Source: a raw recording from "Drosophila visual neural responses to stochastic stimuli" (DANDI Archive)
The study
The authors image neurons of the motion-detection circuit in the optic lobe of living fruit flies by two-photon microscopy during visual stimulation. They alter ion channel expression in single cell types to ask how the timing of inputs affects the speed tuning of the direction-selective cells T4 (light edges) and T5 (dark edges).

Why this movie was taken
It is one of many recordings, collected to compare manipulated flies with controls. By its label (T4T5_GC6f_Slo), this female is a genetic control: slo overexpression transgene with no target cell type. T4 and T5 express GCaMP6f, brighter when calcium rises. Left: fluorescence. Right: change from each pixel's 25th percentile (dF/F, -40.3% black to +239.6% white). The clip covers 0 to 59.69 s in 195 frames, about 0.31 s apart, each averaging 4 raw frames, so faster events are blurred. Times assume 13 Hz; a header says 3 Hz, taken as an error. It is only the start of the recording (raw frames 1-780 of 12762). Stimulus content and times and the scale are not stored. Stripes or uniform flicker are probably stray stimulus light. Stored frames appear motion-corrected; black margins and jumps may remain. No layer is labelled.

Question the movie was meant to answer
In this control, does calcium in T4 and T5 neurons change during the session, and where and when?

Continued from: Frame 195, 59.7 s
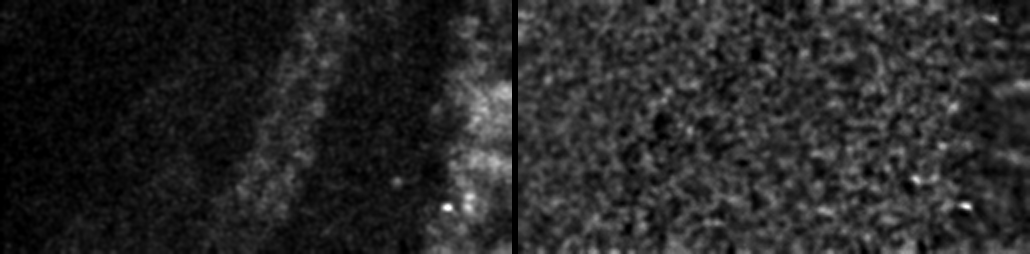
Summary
T4 and T5 cells compare differently delayed inputs from neighbouring points in visual space. Motion in a cell's preferred direction depolarizes it, calcium enters and GCaMP6f brightens. For most of this minute, the labelled arbors of the dim paired strip rested (for example 0.0, 18.2 and 59.7 s). Three brief waves broke that rest, at 7.4–8.9, 31.4–33.5 and about 56.6–57.5 s. Each recruited neighbouring processes in turn, in the same direction along the strip; where it was well resolved, a group fell to about a quarter of its peak within 0.6 s. The third was about a fifth as strong, and movement hides its start. Each came just before a slow, field-wide rise in background, probably stray stimulus light, so an edge crossing the retinotopic map probably drove them. The bright band, most likely T4/T5 cell bodies, showed no wave; its average rose about 6% at 8.0 and 32.6 s, not clearly separable from movement. Its streaks, and the changes in the steadily bright spots, followed displacement or focal shifts.

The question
Partly answered. Calcium in T4/T5 processes does change, briefly and locally, in the dim strip, mostly on the line farther from the bright band. The clearest frames are 8.0–8.6 s and 32.0–33.2 s, where clusters brighten in both fluorescence and dF/F without matching losses beside them; 56.9–57.2 s supports a third episode. Frames at 18.2 and 40.6 s show the strip at rest. The movie cannot say exactly which stimulus drove the activity or whether T4 or T5 responded, because stimulus times and layer labels are missing. Four other control flies also respond briefly and locally, two of them with the same transgene at nearly the same times, so the episodes look typical; normal speed tuning cannot be judged here.

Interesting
First, activity passed one way along the strip in all three waves, taking about 1.2 s over the stretch shared by the two strong ones. I am confident of the sequence, less of the cause; reversing the edge should recruit other direction layers, and their activity should travel in the opposite order.

Second, the waves recurred 24–25 s apart, and the background light cycled with them, rising after each wave and falling at about 20–25 and 44–48 s. The same light cycle appears in the four other controls, so a repeated stimulus is much likelier than spontaneous activity. The strip did not visibly answer the dimming, although some other flies were active then; a light-edge or direction preference could explain this. A stimulus log would decide.

Third, one line responded more strongly. In other work lobula plate layer 1, the most frontal, prefers front-to-back motion and layer 4, the most posterior, downward motion (PMC5582866), and the cell bodies lie in the cortex beside the lobula plate (PMC6797552). The strip may therefore be lobula plate, its lines layers with different preferences. The bias and the cell-body reading are fairly certain, the layer identities tentative. Motion in four directions, T4- or T5-specific drivers and a nuclear marker would test them.

